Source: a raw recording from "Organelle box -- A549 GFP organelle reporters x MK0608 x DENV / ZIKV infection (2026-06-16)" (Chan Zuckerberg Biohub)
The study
Live A549 human lung adenocarcinoma cells, each well with one GFP organelle marker and one mCherry virus reporter, are filmed with or without dengue or Zika virus, and with the viral replication inhibitor MK-0608 or its solvent DMSO.

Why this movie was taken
It is one of 16 fields of the dengue plus DMSO well (C1) in a systematic collection, not chosen for what it shows. Companion wells with this marker are uninfected with DMSO, uninfected with MK-0608 (30 uM), and dengue with MK-0608. Top left: GFP-SEC61B (endoplasmic reticulum), maximum projection that may not span the whole cell depth. Top right: label-free phase, one plane. Bottom left: mCherry reporter pAL40, a dengue infection sensor; from general knowledge, such sensors are anchored in the endoplasmic reticulum and enter the nucleus once cut by the viral protease. Bottom right: merge, GFP green, mCherry magenta. Spinning-disk confocal, 0.353 µm per pixel, gamma 0.7, fixed contrast, bright parts can saturate. Four frames at 0, 6, 12 and 18 h after the first; filming began a few hours after virus was added, exact time and dose not given. Cells can move, divide or detach unseen between frames. No bleaching, drift or focus correction was added.

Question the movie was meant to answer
Do the distribution of the sensor and the appearance of the endoplasmic reticulum marker change over 18 h in dengue-exposed cells without the drug, and if so, when and in which cells?

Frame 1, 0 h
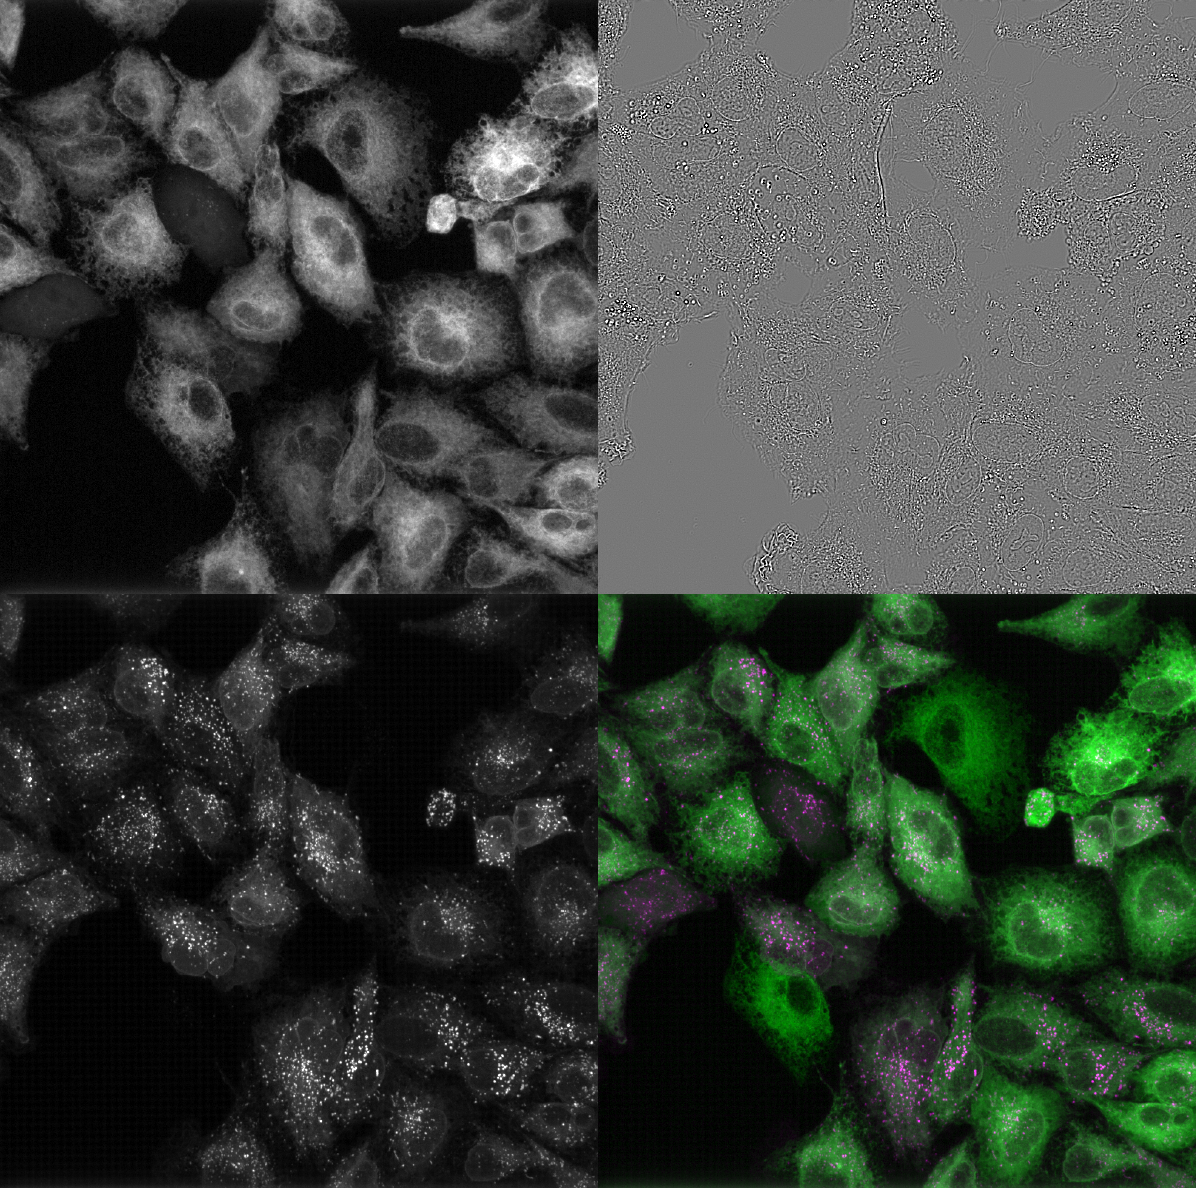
These A549 lung cells are the host dengue needs. Dengue translates its RNA into one polyprotein at the endoplasmic reticulum (ER), the viral NS2B-NS3 protease helps cut it up, and in other work replication takes place in pockets of remodelled ER membrane. SEC61B, a subunit of the ER's protein-translocation channel, marks that membrane. The mCherry sensor should stay tethered to the ER until the protease cuts it, then gather in the nucleus. DMSO leaves viral RNA synthesis unblocked, so the movie asks which cells develop protease activity and whether their ER reorganises.

At this point the cells show no clear sign of protease activity. The sensor faintly outlines nuclear envelopes and the cytoplasm, and no nucleus is distinctly filled. Its many bright puncta are probably lysosomes holding acid-resistant mCherry, though sensor aggregates could look similar. SEC61B traces nuclear rims and a network that is dense around the nucleus and lacy at the edges, the usual ER layout. Expression is uneven: two spread, SEC61B-positive cells carry almost no sensor and could not report infection, while two sensor-positive cells have little SEC61B. One small, rounded, bright body may be a dying cell or a fragment. Cells without nuclear sensor may still be infected, because cleavage comes only after viral protein is made.

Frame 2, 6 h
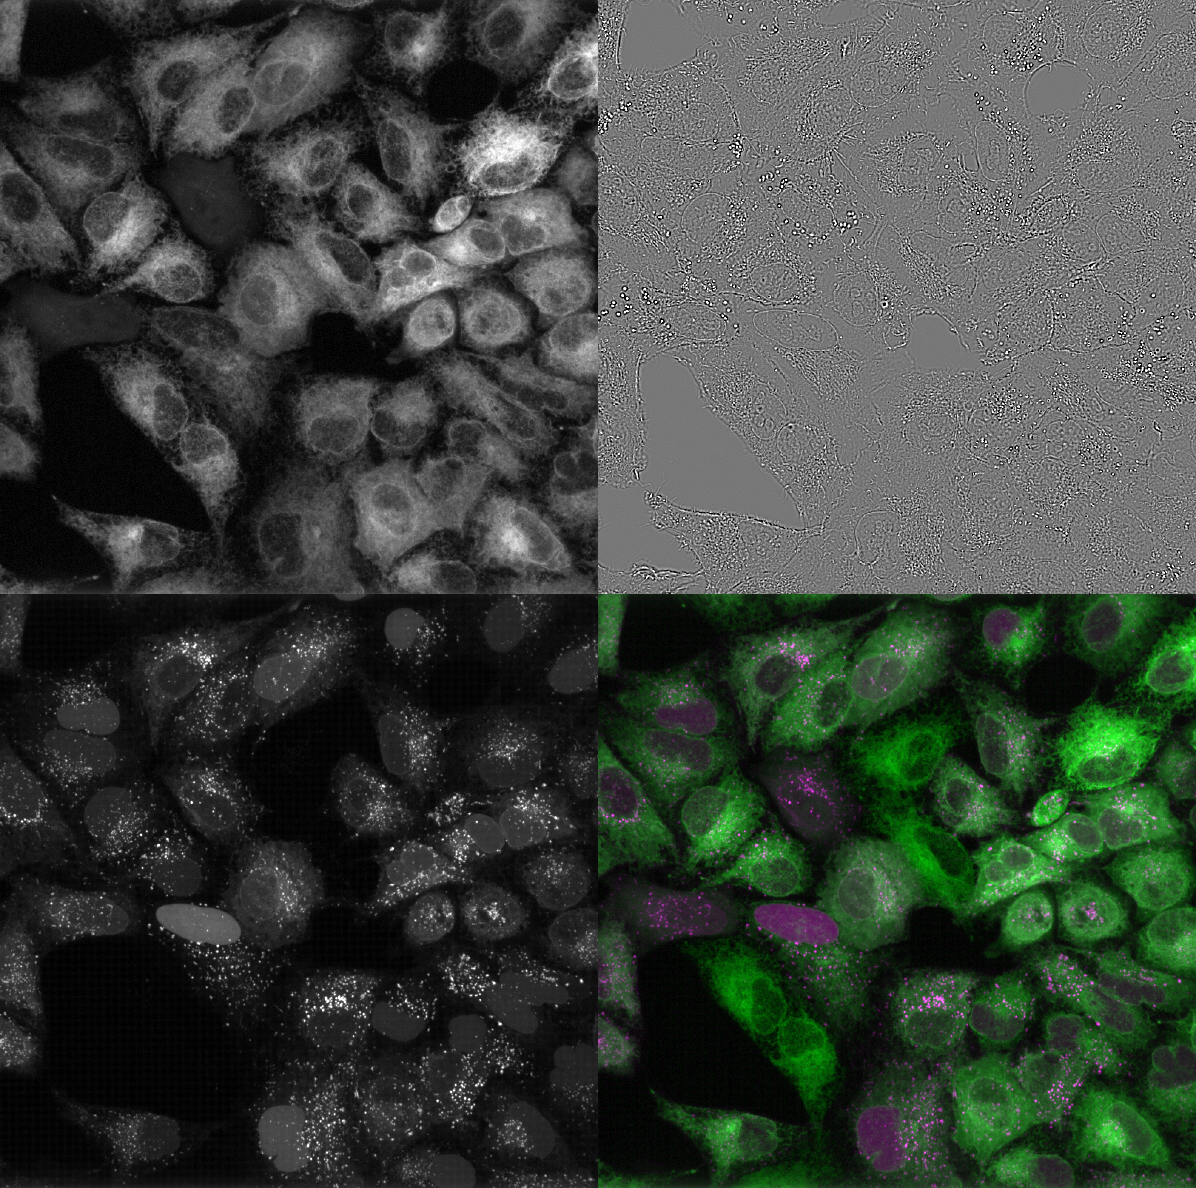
Viral protease has probably become active in many cells within these 6 h, freeing the sensor from the ER so that it collects in nuclei. Nuclei that showed only faint rims are now evenly filled, two of them strongly: an elongated nucleus in a cell with weak SEC61B and a lobed one near the lower edge. Many others are only dimly filled, and some sensor-positive cells still lack clear filling. This spread could reflect different times of viral entry, protease levels or sensor expression. Non-specific cleavage is an unlikely cause, because uninfected fields of the same age show no such filling. A few dimly filled nuclei do appear in dengue cells given MK-0608, so some early protease may be translated from incoming genomes before much new viral RNA is made.

The ER has not visibly reorganised to match: SEC61B still traces nuclear rims and a network in the brightest-nucleus cells, and compact SEC61B patches are no more frequent than at the start. Cleavage therefore precedes any ER change resolvable here. Puncta persist, as expected if they hold sensor beyond the protease's reach.

The two sensor-poor cells now appear as two pairs, suggesting each divided unseen; they remain unable to report infection. A large sensor-positive cell has likewise been replaced by two small, rounded neighbours, probably its daughters, whose nuclei are not clearly filled.

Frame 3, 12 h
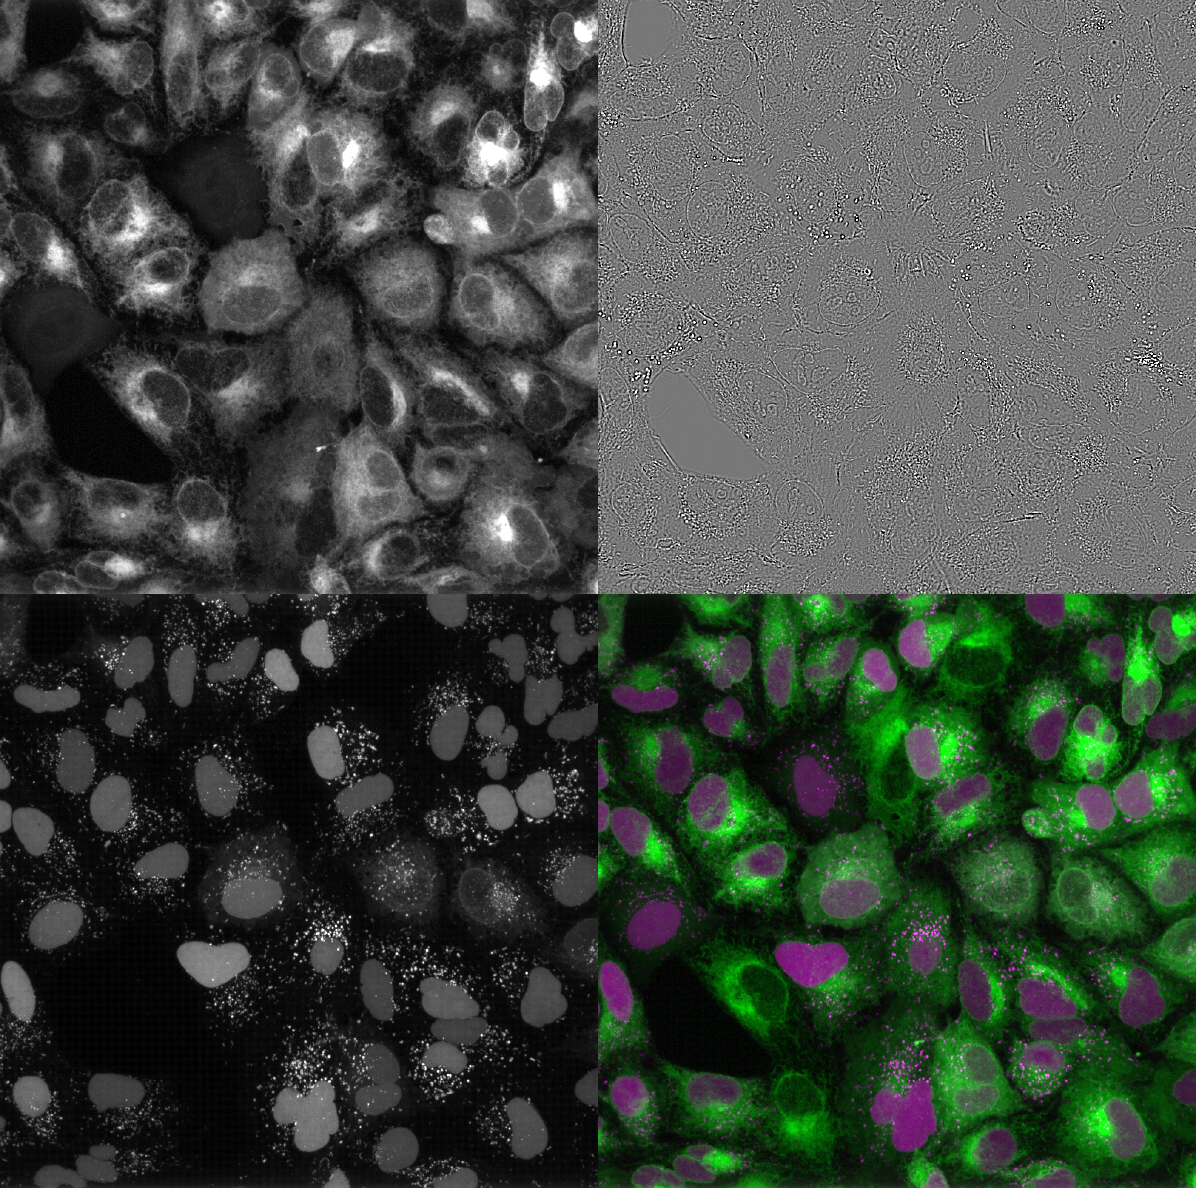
Dengue protease has probably now cut most of the sensor in most reporting cells. Their nuclei are evenly filled, while the ER and cytoplasmic haze has fallen to about half, so the sensor has moved rather than simply been made in larger amounts; in uninfected fields the haze stays and nuclei do not fill. The two SEC61B-poor cells have also converted. A few cells lag: two neighbours right of centre keep sensor on the ER with unfilled nuclei, and a broad cell beside them has both pools, suggesting partial cleavage. The two neighbours lie where the rounded pair was, so they may be those recent daughters.

The ER has now changed too. In many converted cells SEC61B is concentrated in a dense patch against one side of the nucleus, whereas the lagging cells keep a more even network. Compact patches have more than doubled, to about 37 in this field, but have not increased this way in uninfected or MK-0608 fields that filled with cells as well, so crowding alone is a poor explanation. This fits other work in which flaviviruses gather ER into large perinuclear replication compartments [PMC10754076]. The link to the sensor is imperfect: the strongly converted lobed-nucleus cell shows only faint, diffuse SEC61B. Some sensor-poor cells also have juxtanuclear SEC61B patches; they are probably infected, but their sensor cannot tell us.

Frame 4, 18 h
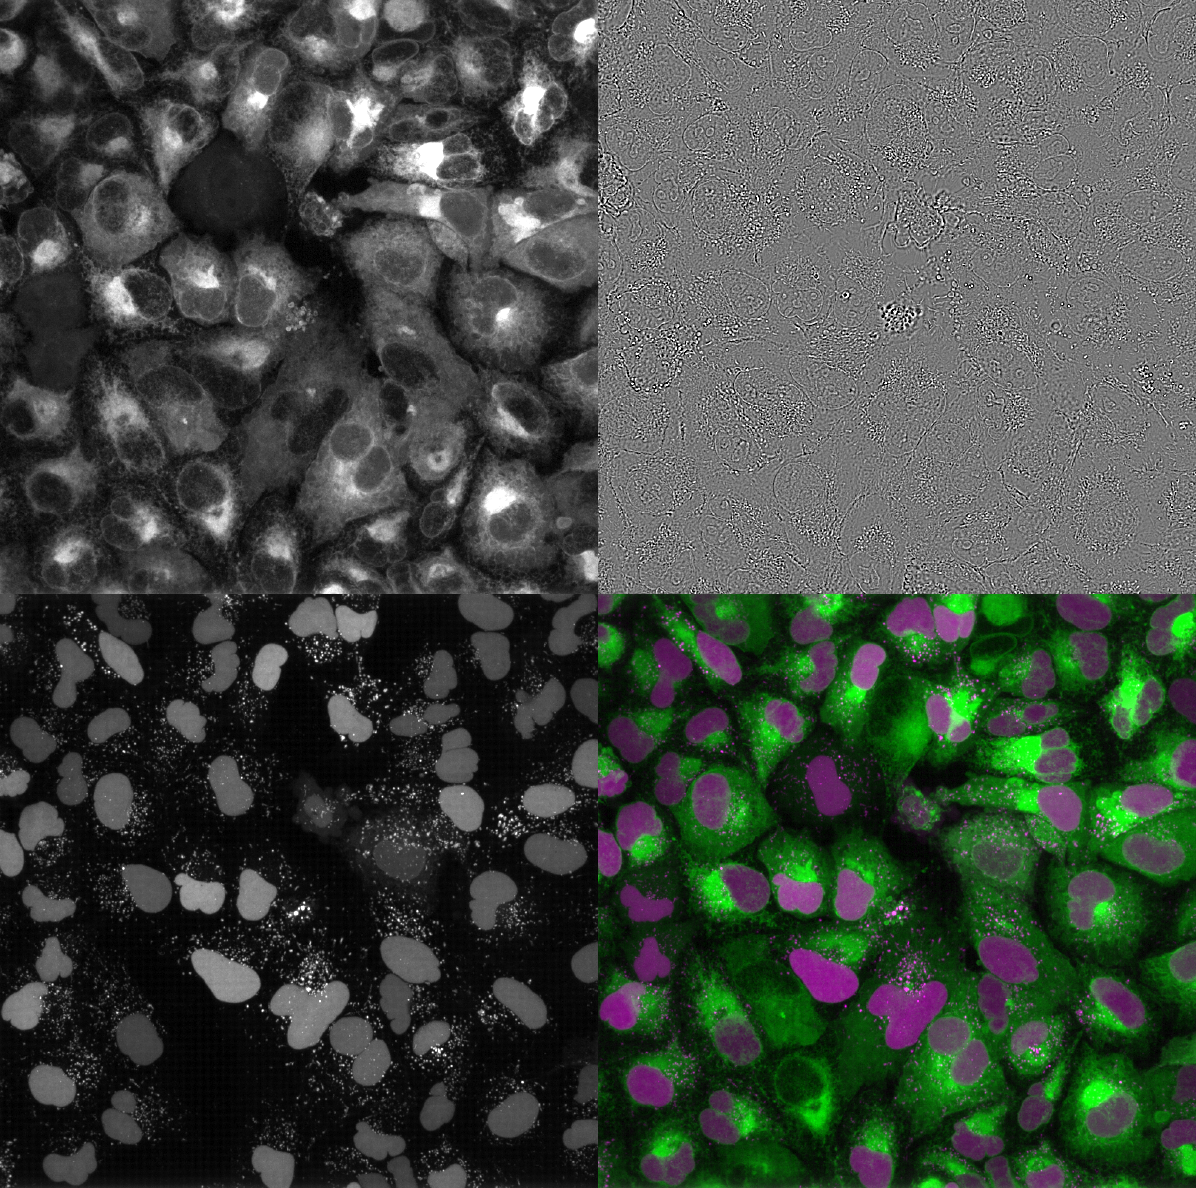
Viral protease activity has probably now reached nearly every cell able to report it. Of the two lagging neighbours, one appears to have converted: the cell at its position has a filled nucleus and little sensor left on the ER. The other has begun to convert: its nucleus is now evenly filled and about twice as bright as its cytoplasm, but much dimmer than most nuclei, and sensor remains on its ER. It is probably infected late or cleaving slowly.

ER reorganisation has gone further. In many converted cells SEC61B is packed into a brighter, more compact mass beside the nucleus, often in a notch or between lobes, while the remaining laggard keeps a diffuse network. In the newly converted neighbour a compact mass now sits in a notch its nucleus appeared to have already at 12 h, before the mass formed, so there the ER probably condensed into an existing hollow. Some converted cells lack a strong mass, including the lobed-nucleus cell, whose weak SEC61B could hide one, so cleavage and visible ER compaction remain imperfectly coupled.

Such masses are rare in uninfected fields and in a dengue field given MK-0608, although many nuclei there have filled by now, less brightly. ER compaction therefore seems to need more replication, or more viral protein, than sensor cleavage does. A shrunken, blebbed body with diffuse sensor and a granular remnant nearby suggest cell death, but a similar blebbed body occurs without virus, so its cause is open.

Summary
Dengue translates its polyprotein at the ER, where its protease can also cut the ER-anchored sensor and release mCherry to the nucleus. At 0 h the sensor lay on nuclear envelopes, ER and bright puncta with no distinctly filled nucleus, and SEC61B formed an ordinary network. By 6 h two nuclei were strongly filled and many dimly, while the ER looked unchanged. By 12 h most reporting cells had filled nuclei and the ER and cytoplasmic haze had halved, which indicates relocation of sensor, probably through viral cleavage. Many of these cells now held SEC61B in a patch beside the nucleus. By 18 h nearly every reporting cell had converted, and patches were more numerous, brighter and more compact, probably because replication remodels this membrane. One clear laggard was only partly converted and kept a diffuse ER, and one shrunken, blebbed body suggested cell death. The field also became more crowded, so division or migration added cells during the infection.

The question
Yes, both distributions change. Sensor relocation begins between 0 and 6 h in some cells, spreads to most reporting cells between 6 and 12 h, and is nearly complete at 18 h. A similar sensor in other work began moving about 8 h after infection and averaged half its maximum at about 14 h [PMC9640912]. SEC61B condensation appears between 6 and 12 h and strengthens by 18 h, mainly in converted cells but not in all of them.

Companion wells tie both changes to dengue. Uninfected fields, with or without MK-0608, show no evenly filled nuclei and few compact SEC61B patches (4 to 17 per field at 18 h, against 47 here), though they became crowded too. In a dengue field given MK-0608 many nuclei filled, but later and less brightly, and patches stayed at 14. Cleavage thus seems to need less viral activity than ER condensation; limited translation of incoming RNA or incomplete inhibition could explain it. Another dengue plus DMSO field repeated the main pattern, and its unconverted cells also kept a diffuse ER. Sensor-poor cells cannot report, six-hour gaps hide exact order and identity, and each condition is a single well.

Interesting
First, many SEC61B masses at 18 h sit in a nuclear notch or between lobes. They probably gather in existing hollows: one late converter seems to have had its notch before its mass, and converted nuclei in the MK-0608 field look about as often lobed without masses. Further deformation by the mass is not excluded. In uninfected A549 cells given TGF-beta, lobing depends largely on vimentin [PMC11647624]. Frequent imaging with lamin and vimentin markers, plus double-stranded RNA and NS3 staining, would test it.

Second, the two strongest converters at 6 h both had weak SEC61B, but chance or higher sensor expression may explain this. The two nearly SEC61B-negative cells were not early strong converters, and in another field of this well some such cells were still unconverted at 18 h. Confidence is very low. Sorting cells by SEC61B level before infection would test it.

Third, two daughters of one cell may have been the last clear pair to convert. Rounding or division during early infection might delay viral protein build-up, or the mother may simply have met virus late. Confidence is low, as the lineage rests on position across six-hour gaps. Imaging every 20 minutes would test it.

